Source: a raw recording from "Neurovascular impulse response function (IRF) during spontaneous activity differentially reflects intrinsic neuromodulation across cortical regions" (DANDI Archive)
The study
The authors use widefield imaging of dorsal cortex in awake, head-fixed mice to ask whether the coupling between spontaneous neuronal activity and haemodynamics depends on neuromodulators (norepinephrine, acetylcholine).

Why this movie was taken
It is one of many resting-state recordings, with no stimulus, and was not chosen for what it shows. Female Thy1-jRGECO1a mouse, windows over both hemispheres, anterior up (the picture may be rotated or mirrored). Left: neuronal calcium (jRGECO1a). Middle: acetylcholine (GRAB-ACh). Right: total haemoglobin from reflectance (brighter is more blood volume). All show the same field as change from each pixel's clip median, so grey levels are relative; black is outside the exposed cortex. Ranges: calcium -5.7 to +13.4% dF/F, GRAB -3.6 to +7.2% dF/F, haemoglobin -2.5 to +3.4 uM. 181 frames, 0.3 s apart, 0 to 54 s; every second GRAB and haemoglobin frame is interpolated. Single cells are not resolved; maps are smoothed and haemoglobin-corrected, but vessel artefacts can remain; no motion or bleaching correction was added. No spatial scale. Recorded behaviour: body movement rises at about 14-18, 24-28 and most at 36-40 s; pupil is about 25-28% of eye diameter until 16 s, then larger, widest at about 38-42 s.

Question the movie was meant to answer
How do calcium, acetylcholine and blood volume vary across cortex and time during spontaneous behaviour, and how do they relate to each other and to arousal?

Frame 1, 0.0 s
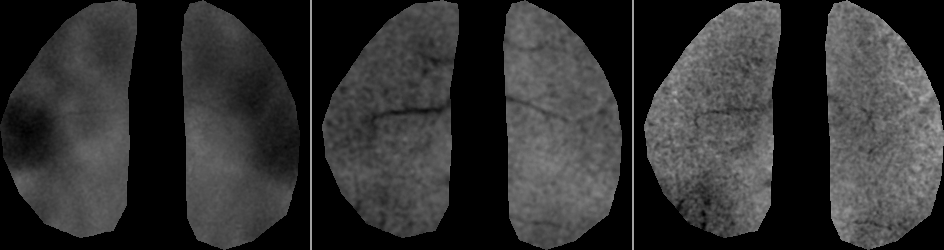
The dorsal cortex of this awake mouse couples three systems. Excitatory projection neurons, which carry jRGECO1a under the Thy1 promoter, report pooled spiking and dendritic calcium. Basal forebrain cholinergic axons release acetylcholine, which GRAB-ACh senses outside cells. Pial and penetrating arterioles dilate or constrict and so change total haemoglobin. From other work, local activity usually raises blood volume about a second later through neuronal, interneuron and astrocyte signals, while acetylcholine and norepinephrine rise with arousal and can act on both neurons and vessels. With no stimulus, the recording asks how these signals move together as the animal shifts its own state.

The mouse begins quiet, with a small pupil. Neurons are not uniformly active: lateral cortex in both hemispheres, probably somatosensory, sits well below its usual calcium level, while medial and posterior cortex is near it. That rough mirror symmetry fits callosal and shared thalamic drive. Acetylcholine is close to its median and fairly even, slightly higher in one hemisphere. Blood volume is also near its median, lower in one posterolateral patch, and does not copy the lateral calcium trough, as a lagging vascular response might allow. The thin dark lines follow vessels and probably reflect incomplete haemoglobin correction, not local acetylcholine loss.

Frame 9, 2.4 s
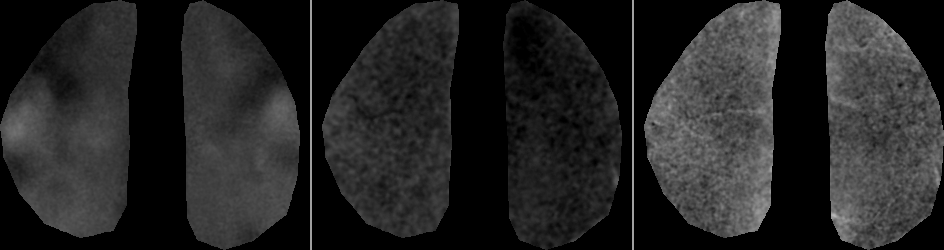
Cholinergic tone drains from the cortex while the mouse stays quiet. GRAB-ACh holds near its median for about a second, then falls in both hemispheres. The fall begins in the anterior medial part of one hemisphere, already low at 1.2 s, and spreads to the rest of it, leaving that side lower. Basal forebrain axons are probably firing less, with acetylcholinesterase clearing what remains. Blood volume falls over the same second, so part of the dip could be residual haemoglobin signal.

Neurons follow a faster, more local rhythm. In one hemisphere the lateral trough turns into a burst by 0.6 s, returns by 1.2 s, and gives way to a stronger burst at 1.8 s, about 3% above the usual level. By 2.4 s smaller patches are active on both sides. Local circuits have therefore fired while acetylcholine drops, so this activity does not need rising cholinergic drive.

Blood volume rises across the cortex by 0.6 s, the low posterolateral patch filling last, then ebbs to slightly below its median by 2.4 s. Lateral cortex shares this general ebb, so it cannot be read as a delayed answer to the first calcium trough. The vessel lines fade from GRAB-ACh as they brighten in haemoglobin, supporting a vascular origin.

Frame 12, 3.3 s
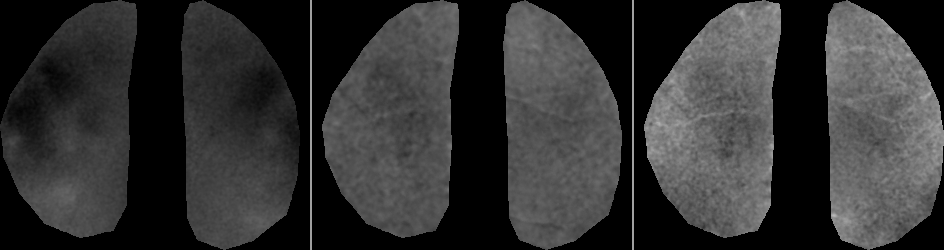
Acetylcholine rebounds across both hemispheres within about a second, so the earlier "drain" was a brief dip rather than a lasting withdrawal. The hemisphere that fell further also recovers more, and its anterior medial cortex goes from lowest to slightly highest. Basal forebrain axons projecting there probably released a fresh pulse, although blood volume rises at the same time and a residual optical signal could add to the change. The pupil record is still small and no movement bout has begun, so cholinergic tone can fluctuate without overt arousal.

Lateral neurons run the opposite way. Their active patches shrink by 2.7 s, small foci appear near both lateral edges at 3.0 s, and by 3.3 s both lateral areas are in a trough again. Synaptic inhibition or a network down phase probably ends each burst; acetylcholine could contribute, but this single coincidence cannot show that.

Blood volume recovers in lateral cortex of both hemispheres as calcium falls, which could be a delayed response to the bursts of the preceding second, while medial mid-cortex stays lower. Because most of the cortex brightens with it, local coupling cannot be separated here from a general swing.

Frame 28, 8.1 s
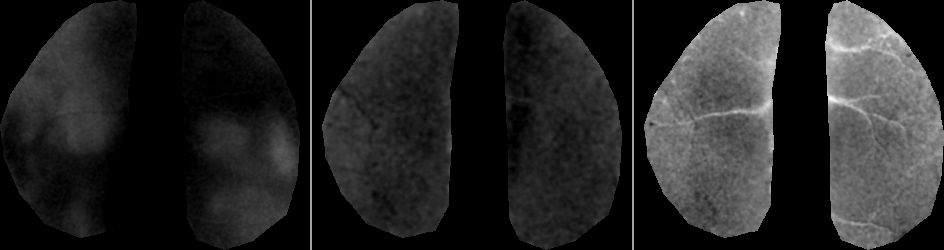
Cortex fires one brief bilateral burst, then sinks into a lower-activity, lower-acetylcholine state while its large vessels stay filled. Calcium recovers from the lateral trough by 4.2 s, and at 5.1 s medial mid-cortex bursts on both sides, about 3% above its usual level, with anterolateral cortex joining in one hemisphere. Body movement is about twice its resting level in these two seconds, so a small movement may have driven it. Activity then breaks into patches, declines from 6.6 s and by 8.1 s collapses across anterior, medial and much of posterior cortex, sparing islands in both hemispheres. Excitatory neurons there have probably entered a shared down phase.

Acetylcholine dips at 4.8 s, rebounds at 5.4 s and is low again by 7.2-8.1 s, so basal forebrain output probably fluctuates over seconds. It now falls with calcium, so the earlier opposite relation was not a rule.

Blood volume is low at 4.8-5.4 s and rises by 6.0 s, about a second after the medial burst, as neurovascular coupling predicts. Tissue then returns toward its median, while large vessels near the midline go on brightening until about 7.5 s and show in their lateral branches. Veins filling downstream would fit; falling noradrenergic constriction could also contribute. The latest acetylcholine fall outruns the small change in tissue blood volume, so residual haemoglobin signal alone cannot explain it.

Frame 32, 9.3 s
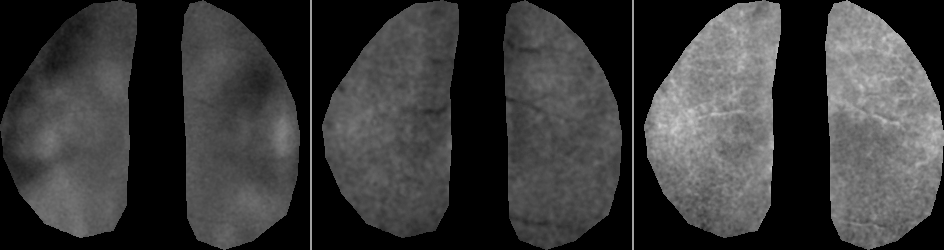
Cortex leaves its shared down phase abruptly, so the state described at 8.1 s was brief. Calcium recovers in medial cortex by 8.4 s and in posterior cortex by 9.0 s, then stays near its usual level, as expected if a network-wide excitatory volley, perhaps thalamic or callosal, reactivated many neurons together.

Lateral neurons keep cycling faster: in one hemisphere they burst at 8.4 s, fall silent at 8.7 s, fire in a compact focus at 9.0 s and shrink by 9.3 s, when the opposite lateral cortex brightens. The two sides are therefore not locked in step.

Acetylcholine bottoms at 8.4 s and climbs only afterwards, lateral cortex of one hemisphere leading and anterior medial cortex of the other last. Its rise thus follows the calcium rebound, though slow sensor kinetics and interpolation blur the order.

Blood volume shifts from bright pial trunks to diffuse tissue, strongest laterally near the bursts, probably as downstream microvessels fill while the trunks narrow. GRAB-ACh rises together with it, most where blood volume rises most, so residual haemoglobin signal may add to the cholinergic change.

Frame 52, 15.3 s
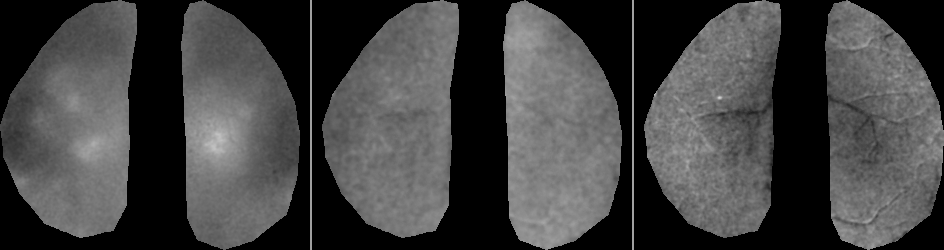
The mouse passes from quiet rest into movement, and its cortex changes pattern. Until 14.4 s, lateral neurons keep alternating: one side bursts at 12.3 s while the other is in a trough, and both are low at 13.2 s. By 15.3 s, just after the movement bout begins, neurons in medial mid-cortex of both hemispheres are strongly active while lateral cortex stays lower. These near-mirror foci probably lie in limb or trunk sensorimotor areas, driven by motor commands and sensory feedback.

Acetylcholine peaks modestly at 10.2 s and sinks by 12.3 s. It recovers first in anterior medial cortex of one hemisphere at 13.2 s, before the recorded movement, then rises across both by 15.3 s, as expected if basal forebrain axons fire with arousal.

Blood volume falls unevenly from its 10.2 s high, and medial cortex and its large vessels are low at 15.3 s. Noradrenergic constriction could contribute; dilation from the new burst may be yet to come. Paired bright and dark vessel edges suggest some tissue motion, and lower absorption could inflate GRAB-ACh.

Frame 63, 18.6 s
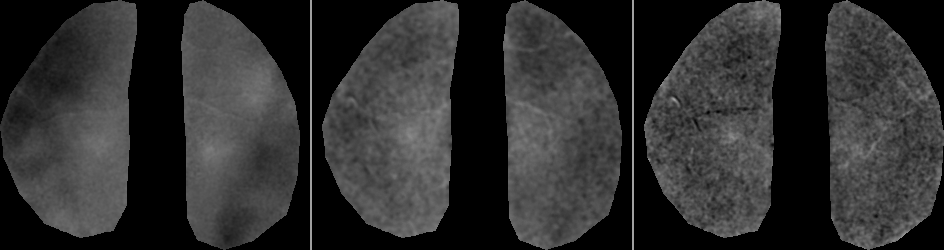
Movement drives neurons in repeated bursts rather than steady activation. Medial mid-cortex of both hemispheres peaks at 15.6 s, about 7% above its usual level, breaks into patches by 15.9 s and fades to half by 16.2 s. A second bilateral burst builds from 17.1 s, peaks slightly higher at 17.4 s, then collapses by 18.0 s, leaving anterolateral cortex of one hemisphere and posterolateral cortex of the other low at 18.6 s. Sensorimotor volleys cut short by inhibition would fit.

Acetylcholine stays raised until 17.4 s, then falls, most clearly anteriorly, although the pupil has enlarged; cholinergic tone and pupil are not interchangeable here.

Blood volume jumps by about 1 uM across the whole cortex at 16.2 s, about half a second after the first burst, and persists longest in posterior cortex and its fine vessels, a plausible dilation. Midline vessels already darken at 16.8 s, and at 17.4 s the whole cortex loses about 1 uM, most at the midline, then recovers by 18.0 s. This is too fast for typical arteriolar tone. Veins were probably compressed or tissue shifted, since the meninges deform during movement in mice (PMC10942541), which could also distort the simultaneous calcium peak. Noradrenergic constriction now looks less likely for the similar 15.3 s dip. Diffuse blood volume is low again by 18.6 s.

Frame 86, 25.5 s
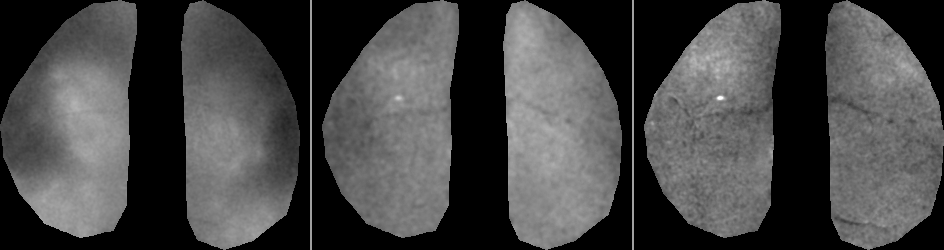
The mouse settles after its first movement bout, then begins a second, and its cortex changes pattern with each shift. As the first bout ends, lateral neurons burst in one hemisphere at 18.9 s, then anterolateral and lateral cortex of both hemispheres fall into the deepest shared trough so far, about 5% below their usual level at 19.2-19.5 s. Acetylcholine and blood volume are also low then. Lateral neurons afterwards resume their alternation: one side is active by 22.2 s, when the opposite side is low, and by 23.1 s that side is raised. This happens with an enlarged pupil, so it does not require deep quiet. At 24.3 s neurons fire in near-mirror anterolateral foci while lateral cortex falls silent; by 25.5 s activity fills medial and posterior cortex, probably orofacial or whisker drive followed by limb and broader input.

Acetylcholine recovers by 21.6-22.2 s with little movement, sags by 24.3 s and surges by 25.5 s, so basal forebrain axons probably fire both within and between bouts.

Blood volume recovers only to its median by 21.0-22.2 s, then falls by 23.4 s, with midline vessels darkening before movement clearly rises. Noradrenergic constriction deserves reconsideration, though posture or tissue shift could precede the recorded bout. Anterior refilling at 25.5 s roughly overlies the 24.3 s foci, as expected for neurovascular coupling.

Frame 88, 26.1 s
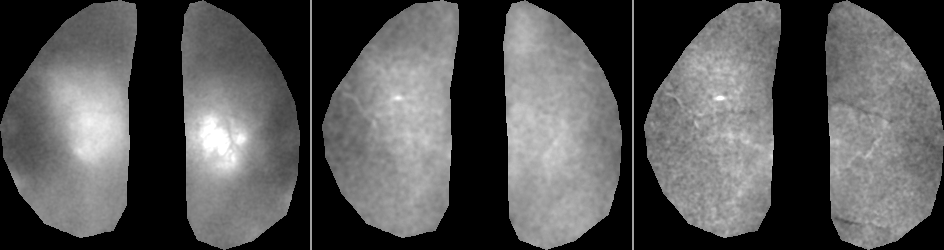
Neurons in medial mid-cortex of one hemisphere erupt into the strongest focal burst so far. Within one frame, at 25.8 s, the diffuse activity there becomes an intense, compact focus that reaches the top of the calcium range; by 26.1 s it is shrinking. In the same frame the opposite hemisphere fires a broader burst with a slightly lower peak, while lateral cortex stays near its usual level. This probably reflects limb areas, with movement or touch of one limb dominating and callosal or bilateral motor drive recruiting the other side. Dark branches across the focus are vessels absorbing light, so its patches are not separate neuronal groups.

Acetylcholine rises substantially and on both sides, from below its median at 24.6 s to about 3-4% above it in medial mid-cortex at 25.8 s, and less in lateral cortex. It does not copy the compact focus, as expected of diffuse basal forebrain release.

Vessel branches in and near the bursting areas look brighter at 26.1 s, but that map is interpolated with the following sample, and they are not yet bright at 25.8 s. Dilation has therefore not been seen at the moment of the burst. Diffuse blood volume shows no comparable focus yet.

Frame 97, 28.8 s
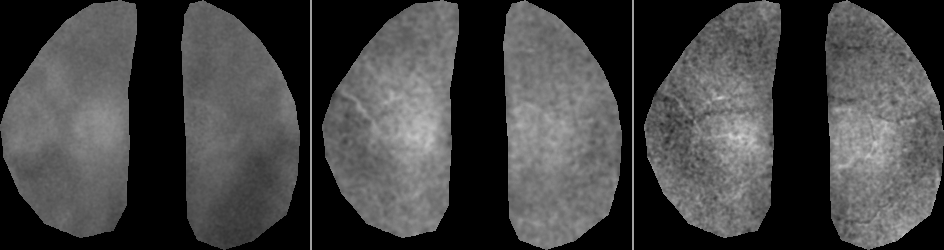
Vessels now deliver the delayed response to the limb-area burst. The intense focus is lost by 26.4-27.0 s, but neurons there stay 4-5% above their usual level until about 28.2 s and only then near quiet; the broader opposite burst fades more slowly still. Pial branches over both areas brighten by 26.4 s, peak at 27.0 s, about a second after the burst, and stay bright past 27.9 s, which favours arteriolar dilation over brief motion. Tissue in medial mid-cortex fills at the same time, highest at 26.4-27.0 s, while the rest of the cortex is only briefly raised. By 28.8 s the raised blood volume is confined to medial mid-cortex at about half its peak. The hemisphere with the broader burst fills more at first, and both are similar later, so filling tracks the amount of active cortex better than the peak brightness of the focus.

Anterior blood volume and large transverse vessels drop at 27.0-27.6 s and partly recover by 28.8 s. Noradrenergic constriction or venous emptying could oppose the local dilation.

Acetylcholine peaks at 26.4 s, holds until 28.2 s, then sinks as movement ends. Its remaining medial patch overlies the blood-volume focus, so residual haemoglobin signal may contribute.

Lateral neurons resume small, shifting bursts, and posterolateral cortex beside the former focus falls quieter by 28.8 s.

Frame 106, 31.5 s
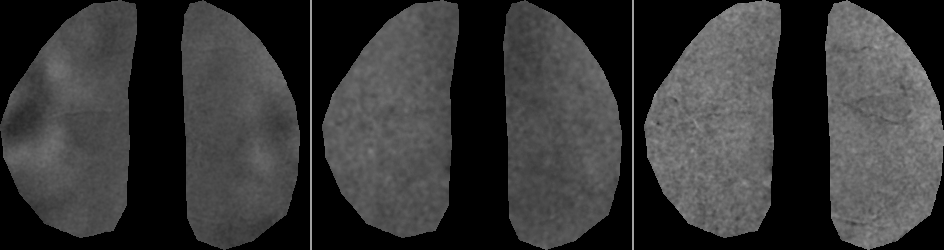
The cortex settles into quiet lateral cycling as the blood-volume response to the limb burst decays. Medial neurons still activate together briefly, near 29.4 s (the rise mostly in one hemisphere) and 30.6 s (in both), each time giving way within about 0.6 s to lateral foci. By 31.5 s one lateral area holds a deep trough flanked by active patches, with a weaker counterpart opposite. Local inhibition probably breaks up activity there, possibly between neighbouring whisker or face areas.

Blood volume falls across the cortex by 29.4 s and large vessels darken. Medial mid-cortex falls too, slightly below its usual level, but stays above its surroundings until about 30.0 s. A weakening local dilation thus persists for several seconds against a wider decrease, possibly noradrenergic. Blood volume is nearly even by 31.2 s.

Acetylcholine ebbs in one hemisphere at 29.4 s while holding in the other, then rebounds in both at 30.6 s with the medial calcium, more strongly in the hemisphere that held. It then ebbs again, lowest in the anterior medial cortex there. The medial GRAB-ACh patch fades with the haemoglobin focus, strengthening the suspicion of residual haemoglobin signal.

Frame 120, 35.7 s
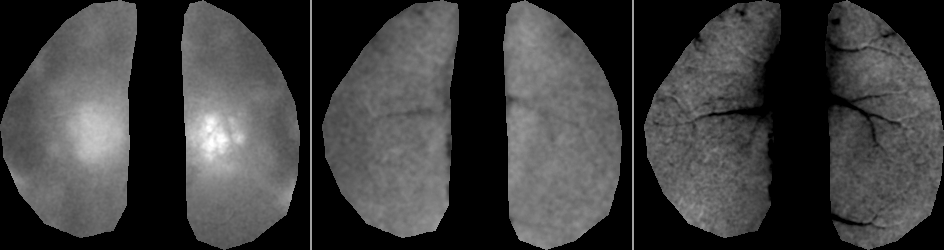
The mouse shifts from quiet lateral activity toward its largest movement bout. Lateral cortex is patchy: at 32.1-32.4 s anterolateral neurons of both hemispheres fall into deep near-mirror troughs while posterolateral neurons fire beside them. At 33.0 s neurons fire briefly in an elongated band in one hemisphere, with a thinner counterpart opposite, then mostly fall quiet. Medial mid-cortex begins to rise at 35.4 s and at 35.7 s erupts bilaterally, intense and compact in one hemisphere and broader in the other. This resembles the 26.1 s limb-area burst, so it probably reflects recurrent sensorimotor drive.

Acetylcholine is lowest around 32.4-33.0 s, recovers unevenly to about its median by 34.8 s, and passes it only as the medial burst begins. A small rise before the burst resembles many fluctuations without one, so it does not show that acetylcholine triggered the firing. The brief anterior GRAB-ACh patch at 33.6 s overlies rising haemoglobin and may be contaminated.

That anterior and lateral filling at 33.6 s follows the 33.0 s calcium rise, as local coupling predicts. Large vessels near the midline darken sharply between 34.8 and 35.4 s, the moment medial calcium starts to rise, so which came first is unresolved. Tissue shift or venous compression at movement onset would fit so fast a change, with bright vessel edges supporting shift; noradrenergic constriction is possible.

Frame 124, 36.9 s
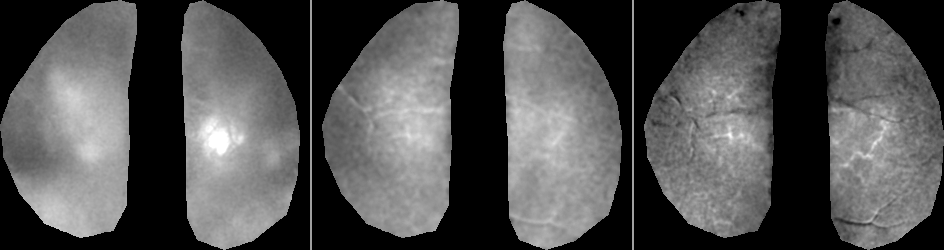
Movement now holds limb-area neurons active instead of letting them burst and stop. The compact focus softens at 36.3 s, then re-intensifies at 36.6 s and is still near the top of the calcium range at 36.9 s, whereas the similar 25.8 s focus shrank within one frame. Repeated motor and sensory volleys probably sustain it. In the opposite hemisphere, activity spreads anterolaterally from 36.0 s and into posterior and posterolateral cortex by 36.9 s, while a lateral patch stays near its usual level, perhaps through surround inhibition or simply because that body area is not engaged.

Pial branches over both active areas brighten by 36.6 s, about a second after the burst, as expected for arteriolar dilation. The large midline vessels recover over the same interval, faster than arteriolar tone usually changes, although anterior blood volume stays low.

Acetylcholine climbs steadily through the interval across mid-cortex of both hemispheres, broader than the calcium focus. It was already rising while blood volume was low at 36.0 s, so haemoglobin cannot explain its onset. Its vessel-shaped lines are suspect, and faint ones in calcium at 36.6 s suggest motion.

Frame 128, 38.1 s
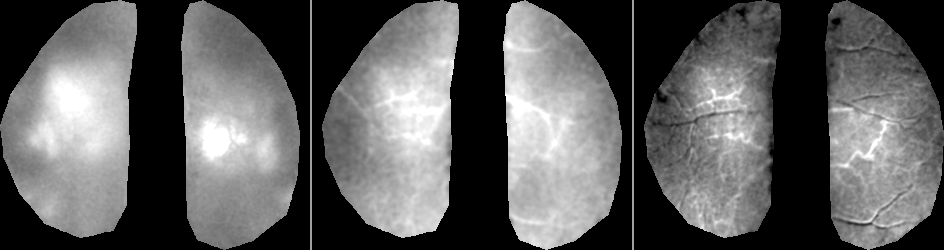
Limb-area neurons keep firing as the movement bout builds, and activity spreads to the opposite hemisphere and into lateral cortex. The compact focus widens at 37.2 s and contracts by 37.5 s but never switches off, suggesting repeated volleys on a sustained drive. The opposite hemisphere stays moderately active until 37.8 s, then erupts within one frame in anterolateral mid-cortex, farther forward than the focus. It is probably recruited by a different body part or motor command, not just echoed across the callosum. Lateral neurons join on one side by 37.8 s and on both by 38.1 s, so the patch that was spared at 36.9 s shrinks.

Acetylcholine climbs broadly in both hemispheres, already rising before this eruption. Its sharp branches match haemoglobin vessels and remain suspect.

Pial branches over the focus stay bright, consistent with sustained dilation. Branches on the side of the new burst were already bright by 37.2 s, so they probably reflect activity there since 36 s; the interpolated blood-volume map at 38.1 s cannot time any answer to the eruption itself. Large transverse vessels darken again at 37.2-37.8 s with paired edges, favouring movement over simple venous refilling.

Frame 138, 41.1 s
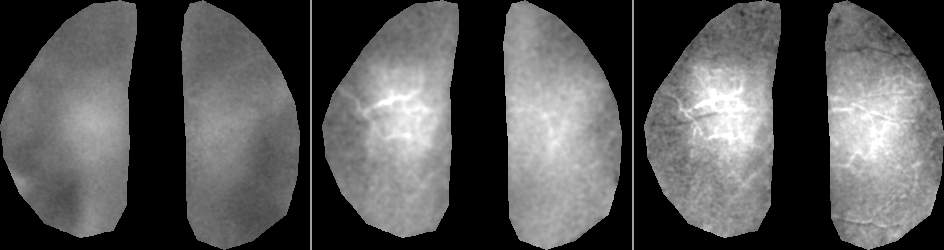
Limb-area neurons reach their strongest firing of the recording so far, then drop out as the largest movement bout ends, while their dilated vessels keep the tissue filled. The compact focus is wide at 39.0 s, and the opposite burst, which had faded by 38.7 s, returns and joins it; at 39.9 s broad areas of both hemispheres reach the top of the calcium range together. Firing weakens from 40.2 s, is still strong at 40.8 s and falls by about half within one frame, leaving at 41.1 s no compact focus but medial calcium still about 5% above its usual level. The pupil record is still near its widest at this drop, so motor and sensory drive, rather than arousal alone, probably sustained the firing.

Blood volume spreads from pial branches into tissue across medial mid-cortex of both hemispheres, strongest at 39.0-39.6 s at about 2.6 uM on each side, and remains high at 41.1 s. The similar filling matches the similar overall calcium on the two sides. Anterior cortex fills briefly by 39.6 s and is low again by 40.2 s, so lasting dilation is regional. The large transverse vessel brightens and darkens within 0.6 s, favouring motion or compression.

Acetylcholine stays broadly high until about 40.2 s, then ebbs. Its remaining branched patch copies haemoglobin and is probably in part residual blood signal.

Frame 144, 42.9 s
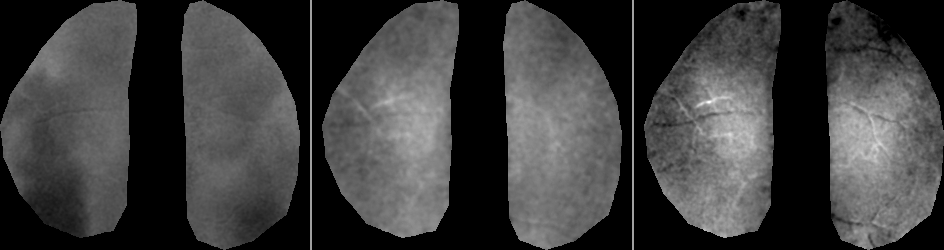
Medial neurons fire once more, so the drop at 41.1 s was a pause, not the end. Calcium ebbs to 41.4 s, and at 42.0 s both hemispheres burst together to about 9% above their usual level, one more patchily and farther back. There, a second focus appears laterally at 42.3 s, before both sides fade. By 42.9 s posterolateral neurons are in near-mirror troughs, probably a shared down phase. Body movement is still two to three times its resting level, as large as in the first two bouts, so continuing limb movement probably drove this burst, although a callosally shared network burst remains possible.

Acetylcholine ebbs overall, with a pause and a slight medial rise in one hemisphere during the burst, so it probably did not trigger it. The fading branched patch still parallels haemoglobin.

Blood volume contracts toward medial mid-cortex as pial branches dim and anterior cortex empties further, steepest around 42.0 s. The earlier dilation is probably ending against a wider decrease, possibly noradrenergic constriction. Medial blood volume stays raised after the new burst but shows no strong added filling by 42.9 s, although that may be too early.

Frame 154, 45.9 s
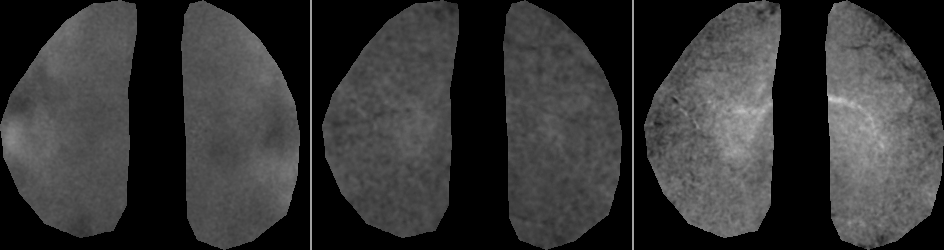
The cortex returns to quiet lateral cycling as cholinergic tone falls to its usual level and its vessels refill. Medial and posterior neurons in both hemispheres burst together at 43.8 s, fall quiet by 44.4 s and activate more weakly at 45.3 s. By 45.9 s a compact lateral focus sits beside a trough in one hemisphere, with weaker patches opposite. Each medial burst is smaller than the one before, as body movement dies away but is still above rest, so fading limb drive is as likely as recurrent thalamic or callosal activity.

Acetylcholine drops steeply by 43.2 s, rises briefly at 43.8 s in one hemisphere only, then stays even and near its median across both. Blood volume does not rise during the steep drop, so added absorption cannot explain it; basal forebrain output is probably declining.

Blood volume dips across the whole cortex at 43.8 s by about 1 uM, then recovers by 44.4 s over most of it and more slowly in anterior cortex. The large transverse vessels lose their dark signal, and their midline segments brighten. The single-sample dip is too fast for arteriolar tone and probably reflects movement or venous compression; the slower anterior refilling fits fading noradrenergic constriction or added filling after the bursts.

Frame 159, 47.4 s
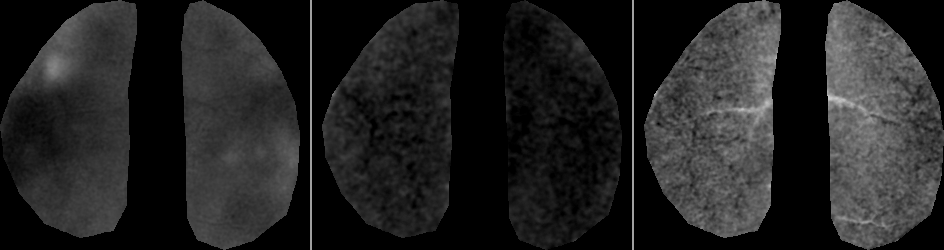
Cholinergic tone drains from the whole dorsal cortex after the movement. GRAB-ACh falls progressively from 46.2 s, first and furthest in one hemisphere, and by 47.4 s both are 2-3% below their usual level, among the lowest values so far. Diffuse blood volume falls only slightly, too little to account for this and in the wrong direction for added absorption; basal forebrain axons have probably reduced their firing while acetylcholinesterase clears the remainder.

Lateral neurons keep cycling, with swings that grow as acetylcholine falls. In one hemisphere, a trough at 46.5 s gives way to a burst at 46.8 s in part of the same lateral area, which fades by 47.1 s. By 47.4 s a compact anterolateral focus fires beside a broad lateral trough, while the opposite side shows only weak patches. Reduced cholinergic desynchronisation may favour such swings, but similar ones occurred earlier.

Blood volume evens out as the medial tissue focus fades and anterior cortex fills. Transverse vessels brighten farther laterally, and a posterior branch appears, probably as large vessels refill, perhaps with noradrenergic constriction easing.

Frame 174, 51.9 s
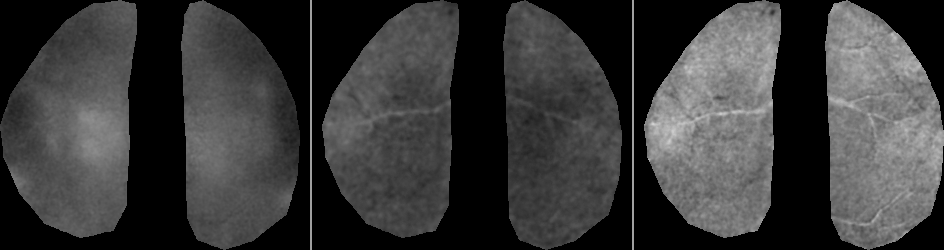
Lateral neurons swing from silence into their strongest, largely bilateral bursts, and their vessels answer locally. After near-mirror anterolateral troughs at 48.0 s, near-mirror anterolateral foci fire at 48.3-48.6 s. Firing then moves back into lateral cortex, peaks at 49.2 s at about 7% above its usual level in one hemisphere and half that opposite, and recurs more weakly at 49.8 s. A haemoglobin focus appears on the stronger side by 49.8 s and grows to 51.0 s; the other side fills later, catching up by 51.0 s. This delay of roughly a second, in the matching place and beginning while recorded movement is at rest, fits arteriolar dilation driven by local activity, added to a smaller rise across the cortex. Lateral edges fire again at 51.0 s, then fall quiet by 51.9 s as medial neurons activate, while the lateral filling persists.

GRAB-ACh rises slightly at 48.6 s, is very low again at 49.8 s, partly recovers at 51.0 s, dips, and is recovering at 51.9 s, still below its median. Its lateral patch and bright vessel lines copy haemoglobin, so they are suspect. The last rise comes without further filling, and as body movement picks up after 50 s, so renewed basal forebrain release probably contributes.

